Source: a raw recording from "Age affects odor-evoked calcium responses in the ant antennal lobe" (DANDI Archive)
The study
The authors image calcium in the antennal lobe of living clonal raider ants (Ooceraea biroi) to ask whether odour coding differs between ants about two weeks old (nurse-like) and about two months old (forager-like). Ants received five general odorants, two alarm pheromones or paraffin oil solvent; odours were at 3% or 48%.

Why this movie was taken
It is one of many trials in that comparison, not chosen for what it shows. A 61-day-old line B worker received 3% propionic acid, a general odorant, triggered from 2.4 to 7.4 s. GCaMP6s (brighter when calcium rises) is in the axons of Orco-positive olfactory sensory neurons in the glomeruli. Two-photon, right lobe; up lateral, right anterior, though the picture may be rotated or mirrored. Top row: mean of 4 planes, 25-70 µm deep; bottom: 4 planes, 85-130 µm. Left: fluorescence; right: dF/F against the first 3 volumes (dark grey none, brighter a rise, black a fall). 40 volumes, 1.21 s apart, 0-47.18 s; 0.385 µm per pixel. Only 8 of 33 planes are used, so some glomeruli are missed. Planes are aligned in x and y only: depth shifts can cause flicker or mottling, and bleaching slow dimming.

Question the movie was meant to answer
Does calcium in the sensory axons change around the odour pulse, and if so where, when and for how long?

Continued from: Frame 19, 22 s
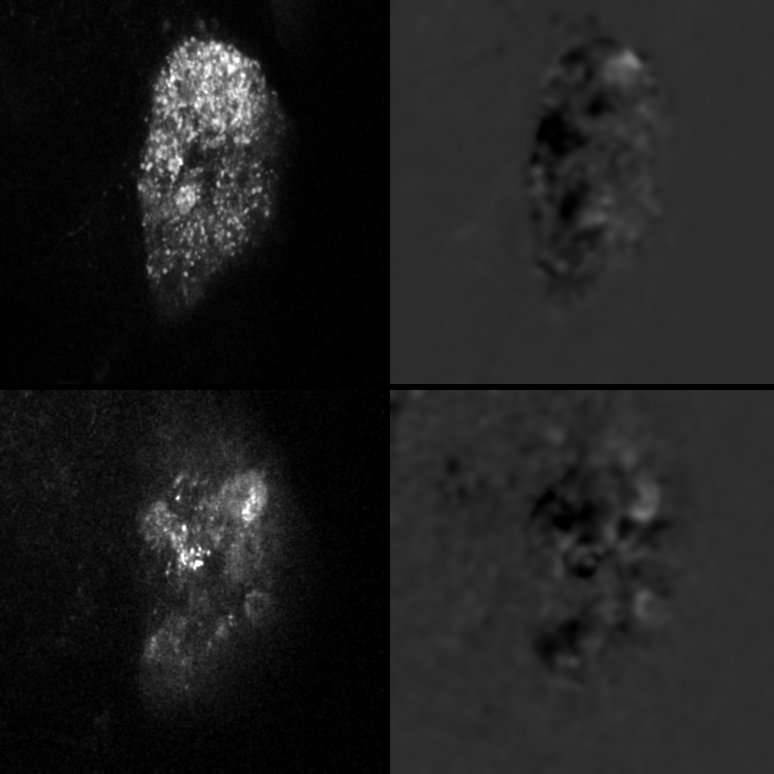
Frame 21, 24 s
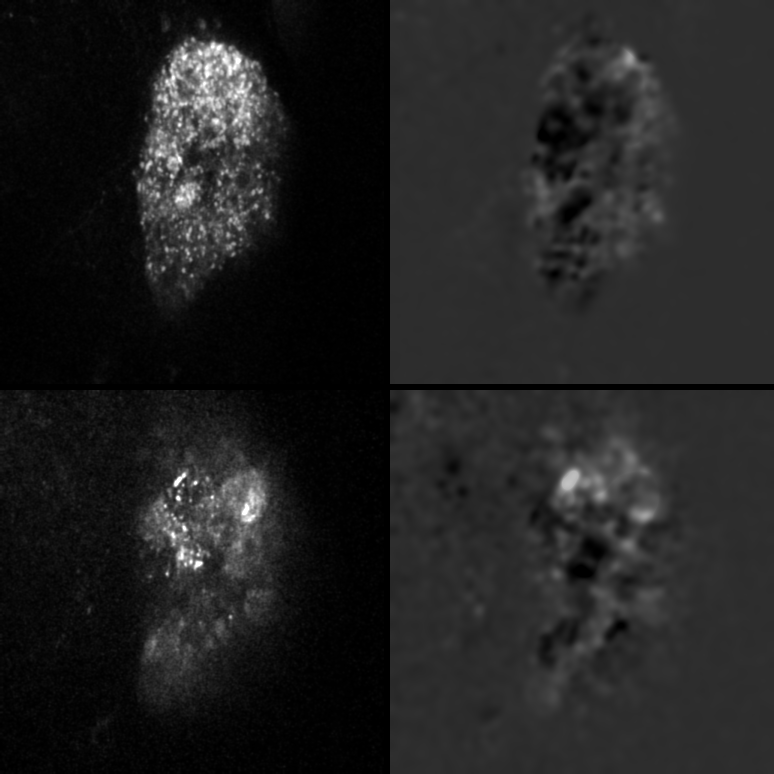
The deep antennal lobe is again changing depth, and the upper axon patch lost at 8 s partly returns. Over two volumes, sharp puncta and one short bright streak, probably a length of axon or a row of terminals, sharpen there, and dF/F climbs from below to well above baseline. Meanwhile the knot below dims, the dark area beside it deepens, and the ring-like anterior glomerulus blurs. Structures trading places like this repeats the swap at 2 s, this time with no odour, which strengthens the view that movement made that patch bright at odour trigger. A local calcium rise could add to the streak, but it comes more than 16 s after propionic acid ended.

The superficial lobe keeps its outline while fine dF/F mottling returns, with stripes at its medial end that suggest small movements during scanning, so the closer alignment at 22 s was brief. The anterolateral bright area keeps its strength, though it is more broken up. On the posterior edge, next to the compact cluster, terminals begin to brighten, to about 20% above baseline at 24 s. The dark posterior patches nearby persist, and their cause stays unresolved.

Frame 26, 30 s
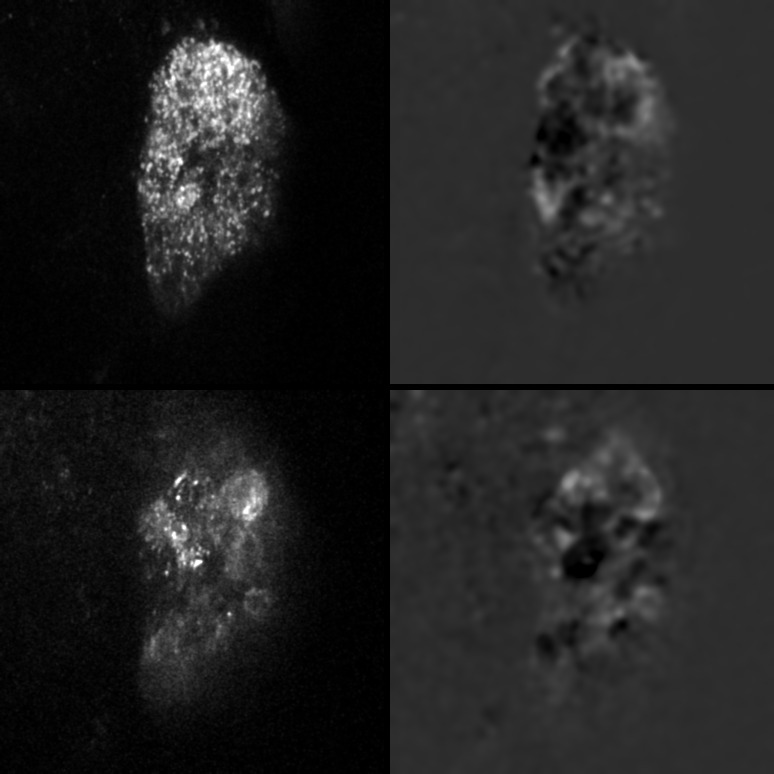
One superficial glomerulus probably takes in calcium late, while the antennal lobe rocks between slightly different depths or tilts. The rocking shows in the deep axons. The upper streak is bright at 24-25 s, fades by 28 s, flares at 29 s and dims again at 30 s, while the ring-like anterior glomerulus and the deep lobe's anterolateral rim do roughly the opposite. GCaMP6s generally decays too slowly for full swings every 1.2 s, so axons moving through the planes are the better explanation.

Over the deep knot, a glomerulus-sized area stays dark throughout, although bright puncta remain within it. That fits terminals still displaced from baseline, though reduced calcium cannot be excluded.

Superficially, a patch about 11 µm across on the posterior edge, beside the compact cluster, behaves differently. It builds over several volumes to about 40% above baseline at 29-30 s, with most of its puncta in place, and does not dim when the streak does. In another trial of propionic acid in this ant, a glomerulus in the same place brightened slowly after the odour; in a 3-hexanone trial it did not. Calcium entry is therefore likely. Beginning about 16 s after propionic acid ended, it may be a delayed response, activity unrelated to the odour, or partly a depth shift. A pale rim around a darker anterolateral core also persists.

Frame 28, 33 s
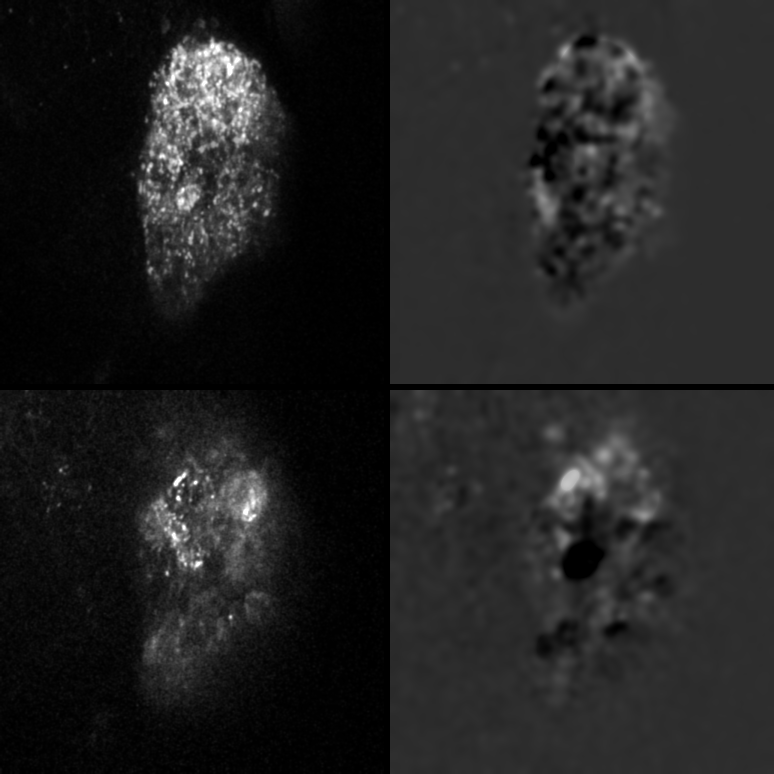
The antennal lobe pauses, then rocks again: 31 s closely matches 30 s, and nearly all of the change comes in the single step to 33 s. The upper deep streak flares while the ring-like anterior glomerulus loses its outline and the anterolateral rim weakens, the same opposed pairing seen at 29 s. Over the deep knot, the last puncta that stood out in dF/F are lost and the dark area becomes uniform. This exchange still fits axons crossing the planes better than calcium rising in one set of terminals as it falls in another.

Superficially, the lobe and compact cluster hold their places, but the pale rim around the anterolateral core and much of the dark posterior patch break into puncta-sized grains. Such texture follows the rocking, so it cannot decide whether those glomeruli are inhibited or displaced.

The posterior-edge glomerulus stays bright, easing only slightly from about 40% to a little over 30% above baseline. It barely follows the abrupt deep swing, so calcium remains a better explanation for it than rocking.

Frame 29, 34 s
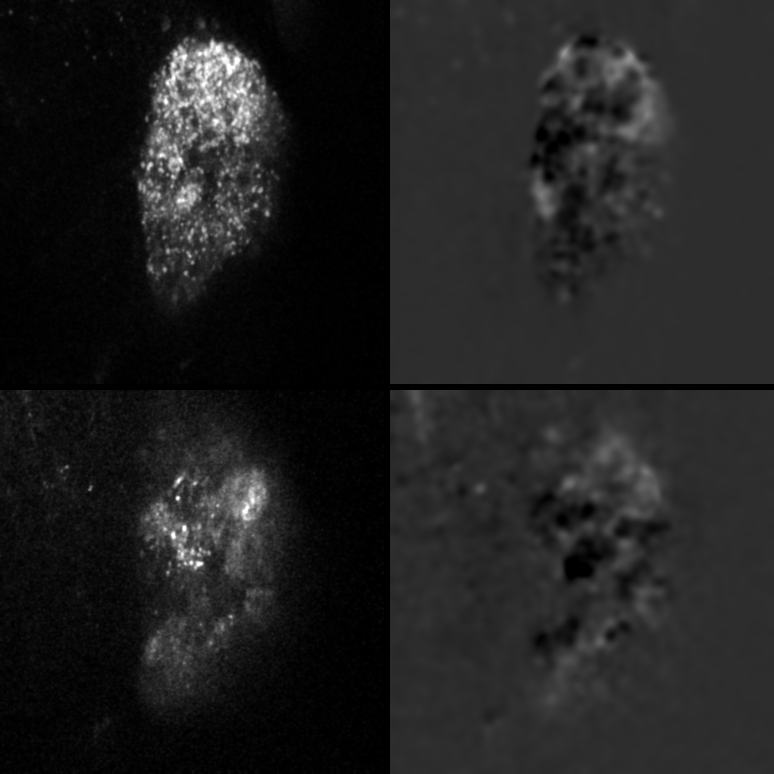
The antennal lobe rocks back within one volume, undoing much of the shift at 33 s. The upper deep streak breaks into dimmer puncta and its dF/F falls from strongly to only weakly positive, while the deep anterolateral glomerulus-like body regains a rounder outline. GCaMP6s should not normally clear that fast, so axons leaving the imaged planes remain the better explanation. Faint fibres outside the lobe also reappear on its posterolateral side.

Over the deep knot, terminals return as a tight group of puncta, and the uniform dark area shrinks and fragments. So quick a partial recovery means that part of the dimming there comes from displacement, although the area stays well below baseline.

Superficially, the lobe and compact cluster keep their places, and the pale rim around the anterolateral core fills in again as the texture shifts back. The posterior-edge glomerulus holds at about 30% above baseline through this swing, so its slow change still looks like calcium. Almost 27 s after propionic acid ended, its link to the odour is uncertain, and nothing else here resembles a response.

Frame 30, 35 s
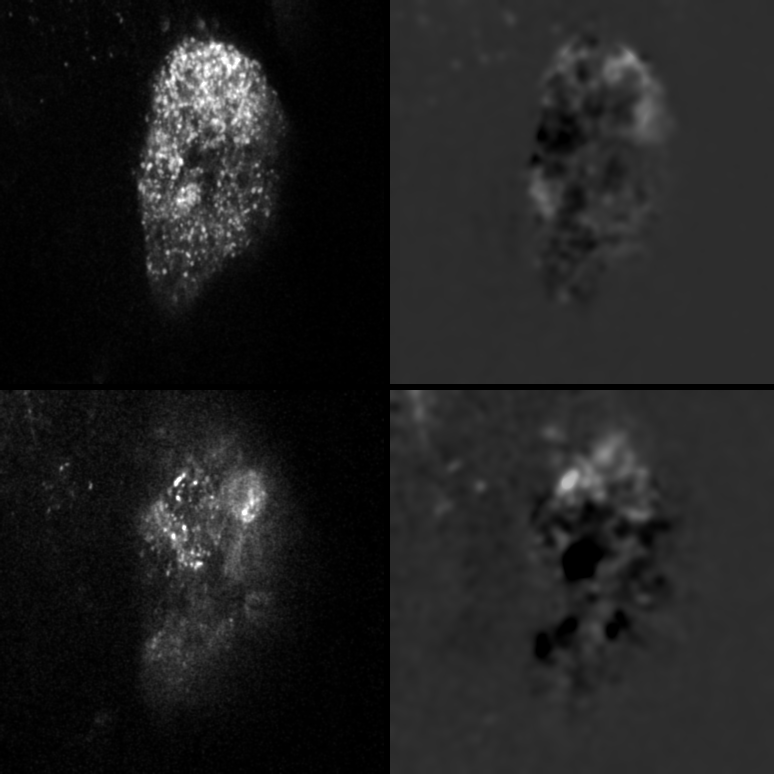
The antennal lobe rocks again, and its deep part returns towards the 33 s position within one volume. The upper deep streak brightens back to strongly positive dF/F, while the dark area over the deep knot grows and becomes uniform. Two smaller dark sites medially deepen as well, and the lower deep lobe loses its row of puncta. GCaMP6s can brighten this quickly, so the streak's rise alone would allow a calcium event. However, this is the same exchange seen at 29 and 33 s, and axons crossing the planes explain both halves of it.

The faint posterolateral fibres outside the lobe persist although the streak has returned, so their appearance does not track the same movement.

Superficially, the terminals stay in place and medial mottling softens. The anterolateral rim persists, and the posterior-edge glomerulus eases only slightly, to about 26% above baseline. Their steadiness through the rocking favours a slow local calcium change in that glomerulus, though 28 s after propionic acid ended this trial alone cannot link it to the odour.

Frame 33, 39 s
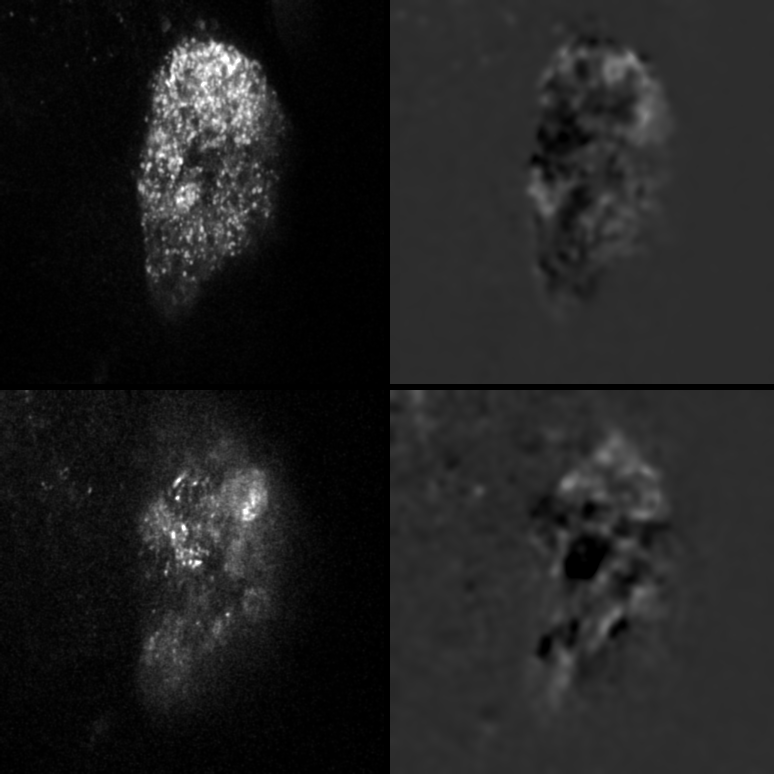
The deep antennal lobe holds still until 36 s, then drifts to another depth or tilt over the next two volumes. The upper deep streak dims and splits into thin arcs, while the ring-like anterior glomerulus and a row of medial axon puncta strengthen. Slower than the earlier one-volume swings, the streak's fall is a pace GCaMP6s decay could match. However, the medial gains run as bright strips beside the small dark sites, as slightly displaced axons would produce, so movement remains likelier.

The deep knot barely recovers, staying nearly a third below baseline, unlike at 34 s when the streak also dimmed. Rocking alone therefore does not set its brightness; lower calcium, bleaching or a lasting depth offset could hold it down.

Superficially, the lobe keeps its outline and the anterolateral rim persists, while part of the posterior dark patches eases at 38 s and returns. The posterior-edge glomerulus has faded to about 25% above baseline from over 40% at 29-30 s, a gradual decline. Over 31 s after propionic acid ended, no other glomerulus shows a convincing response.

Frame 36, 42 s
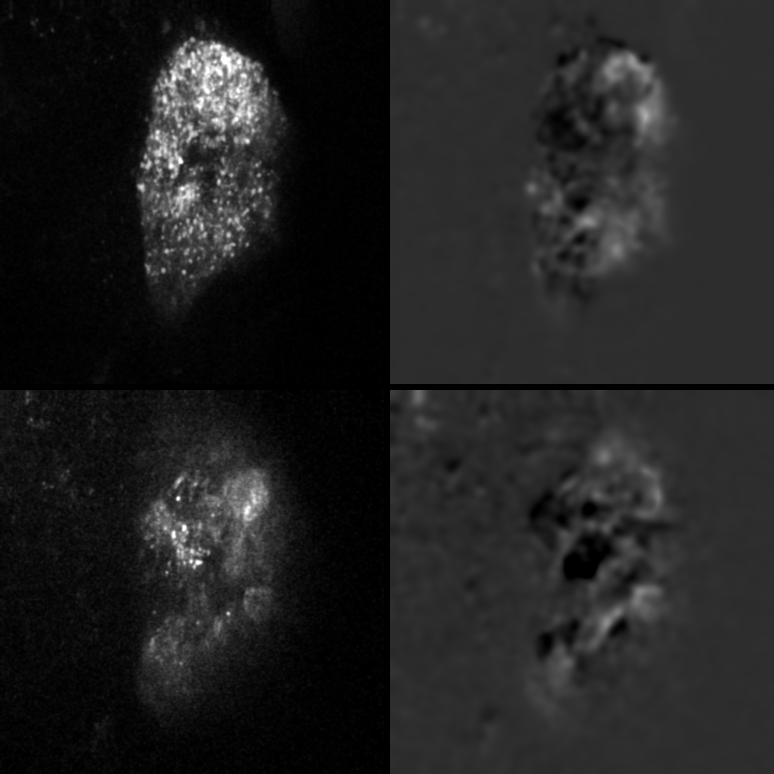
The deep antennal lobe first rocks partly back, then moves further the other way. The upper deep streak brightens briefly at 40 s while the ring-like anterior glomerulus and medial strip weaken. By 41 s the streak has fallen to near baseline, and the ring and strip recover, becoming strongest at 42 s. This interruption weakens the 39 s suggestion that the streak's fall could be one GCaMP6s decay; axons crossing the planes explain both halves better, and specks outside the lobe change by 42 s too.

Over the deep knot, the area stays well below baseline although bright puncta persist, so the axons there are not silent tissue that has vanished; displacement or lower calcium both remain possible.

Superficially, the outline holds while the anterolateral rim and anteromedial area brighten at 42 s and the compact cluster blurs. The anteromedial gain resembles that at 19 s, so a recurring tilt is likely. Calcium may contribute, but almost 35 s after propionic acid ended, nothing links it to the odour.

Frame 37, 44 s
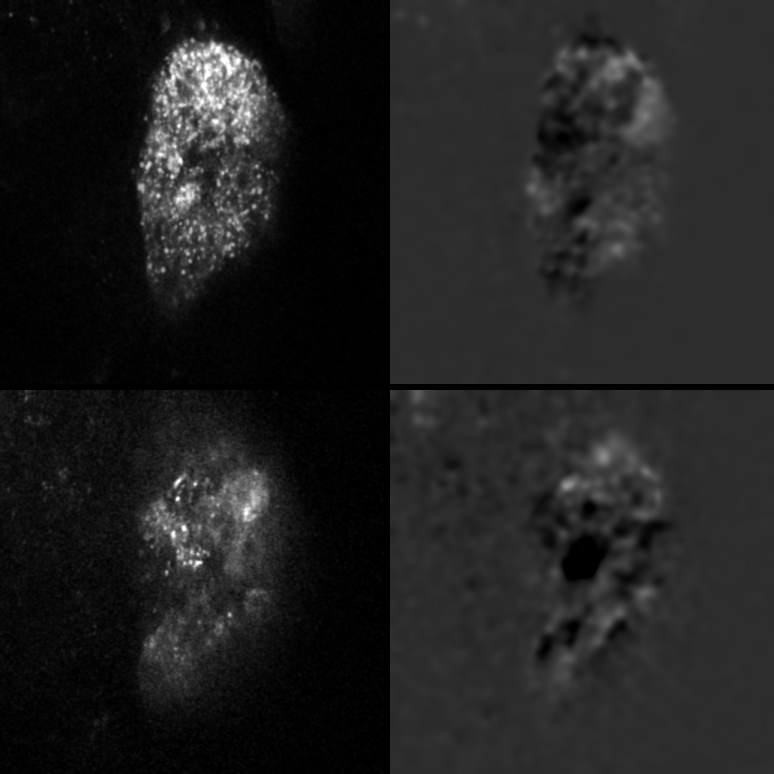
The deep antennal lobe rocks back within one volume, partly undoing the 42 s position. The upper deep streak sharpens into short bright segments and its dF/F rises from near baseline to clearly positive, while the ring-like anterior glomerulus loses much of its outline and the medial strip weakens. This is the same opposed pairing seen at 29, 33 and 35 s, so axons crossing the planes still explain it better than calcium rising in one set of terminals and clearing from another.

Over the deep knot, the dark dF/F area becomes uniform and rounded again, yet its bright axon puncta remain in the fluorescence. The axons are therefore present but dimmer than the mixed baseline, through displacement or lower calcium.

Superficially, the outline holds, the compact cluster sharpens into a rounder, glomerulus-like body, and the anteromedial gain eases, as a reversing tilt would produce. The anterolateral rim persists, but 36 s after propionic acid ended nothing resembles an odour response.

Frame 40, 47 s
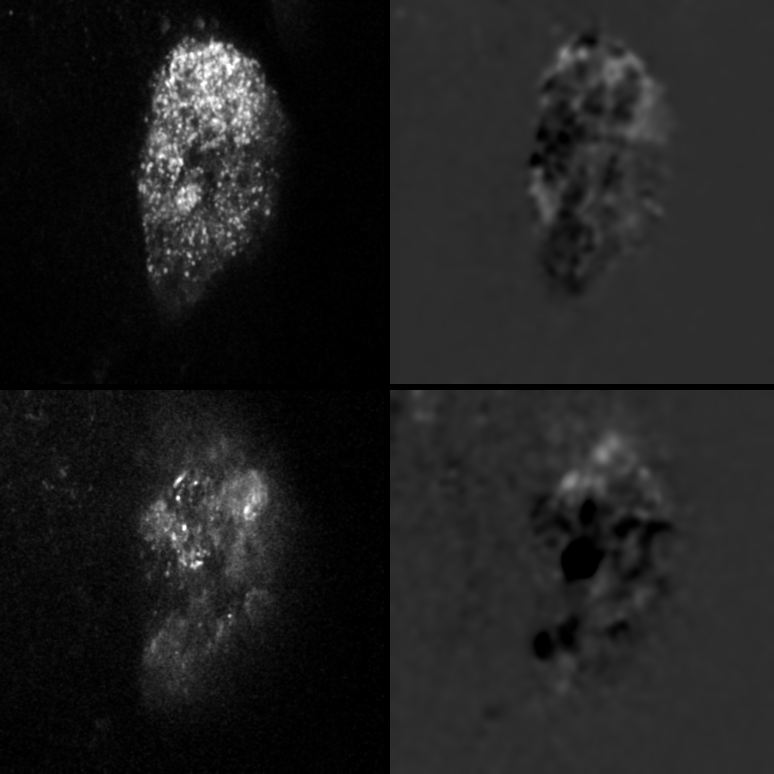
The antennal lobe ends the recording still rocking. It holds until 45 s, swings within one volume at 46 s and swings back by 47 s. At 46 s the upper deep streak falls to near or below baseline while superficial anteromedial terminals brighten and the compact cluster blurs; at 47 s the streak returns, the anteromedial gain collapses and the cluster rounds up again. The same pairing appeared at 42 and 44 s, so superficial and deep axons probably share one tilt or depth change. GCaMP6s would not normally clear and refill this fast.

The superficial medial end darkens as a glomerulus-sized patch at 47 s, but it was mixed one volume earlier, so sustained inhibition is unlikely. The deep knot ends about a third dimmer than at rest, still unexplained.

Across the trial, no glomerulus shows a rise and decay firmly tied to propionic acid. The posterior margin of the deep knot rose during the pulse and was back at baseline by 22 s, but movement hid the middle of its course. The posterior-edge glomerulus rose late, peaked at 29-30 s and still reads about 20% above baseline. A weak response, one hidden by the movement from 8 s, or one in unsampled planes remains possible.

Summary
In this ant, Orco-positive olfactory sensory neurons carry signals from the antenna to glomeruli, where spikes should raise terminal calcium and GCaMP6s fluorescence. At 0 s the terminals glow at rest as superficial puncta and patchier deep axons. The deep axons shift at 2 s, as the odour is triggered. During the pulse (2.4-7.4 s) superficial glomeruli give no clear rise, but the posterior margin of a deep axon knot brightens in place, by about 15-25% at 5-6 s and 25-35% at 7 s.

From 8 s the brain shifts, and by 10-12 s the superficial lobe lies about 6 µm toward the anterior side, so its dF/F collapses because terminals no longer match their baseline. The lobe recoils at 13-16 s. The knot's margin is still about 30% up at 15 s and falls to baseline by 22 s. From 24 to 47 s deep structures trade brightness as the tissue rocks in depth. Meanwhile a posterior-edge superficial glomerulus brightens slowly, peaks about 40% above baseline at 29-30 s and fades to about 20%.

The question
The movie answers only partly. No strong, widespread response occurs during the pulse. The knot's margin is the best candidate for an odour-timed rise, from about 5 s until before 22 s. Its puncta keep their arrangement on both sides of the displacement, but movement hides it at 10-13 s and moves other deep sites by as much, so it is unproven. The ant can respond in these planes: in a 3-hexanone trial one deep glomerulus rose from about 4 s, nearly doubled and decayed over roughly 20 s. The posterior-edge rise starts at 23-24 s, about 16 s after the odour ended. A second propionic acid trial in this ant shows a stronger slow rise in the same place, from about 13 s, and the 3-hexanone trial does not. That favours real calcium and hints at a delayed effect of the acid, but two trials cannot establish it. A weak response, unsampled glomeruli or Orco-independent detection remain possible.

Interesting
1. The posterior-edge glomerulus brightens long after the pulse. Lingering odour, a circuit after-effect, spontaneous activity or slow drift could explain it. I am fairly confident of the rise, much less of its link to the acid. Repeated acid, solvent and no-pulse trials, with odour measured at the antenna, would test this.

2. The large displacement is clear from 8-10 s, after small changes at 7 s. It could be a motor reaction to the odour or airflow, or spontaneous. The same ant's second propionic acid trial shows no comparable slide, so it is not a regular response to this odour. Filming the antennae and body across odour, solvent and no-pulse trials would test the link.

3. The deep knot dims gradually after 16 s, ending about a third below baseline, while the superficial lobe does not dim overall. Lower calcium, lasting displacement or local bleaching could explain it. The dimming is fairly certain; suppression is only a guess. Aligning all 33 planes in depth to a calcium-insensitive marker, with no-odour controls, would separate these. Ring-shaped glomeruli (deep at 0 and 19 s, superficial at 12-13 s) suggest terminals lining an outer shell, which synaptic labels could confirm.

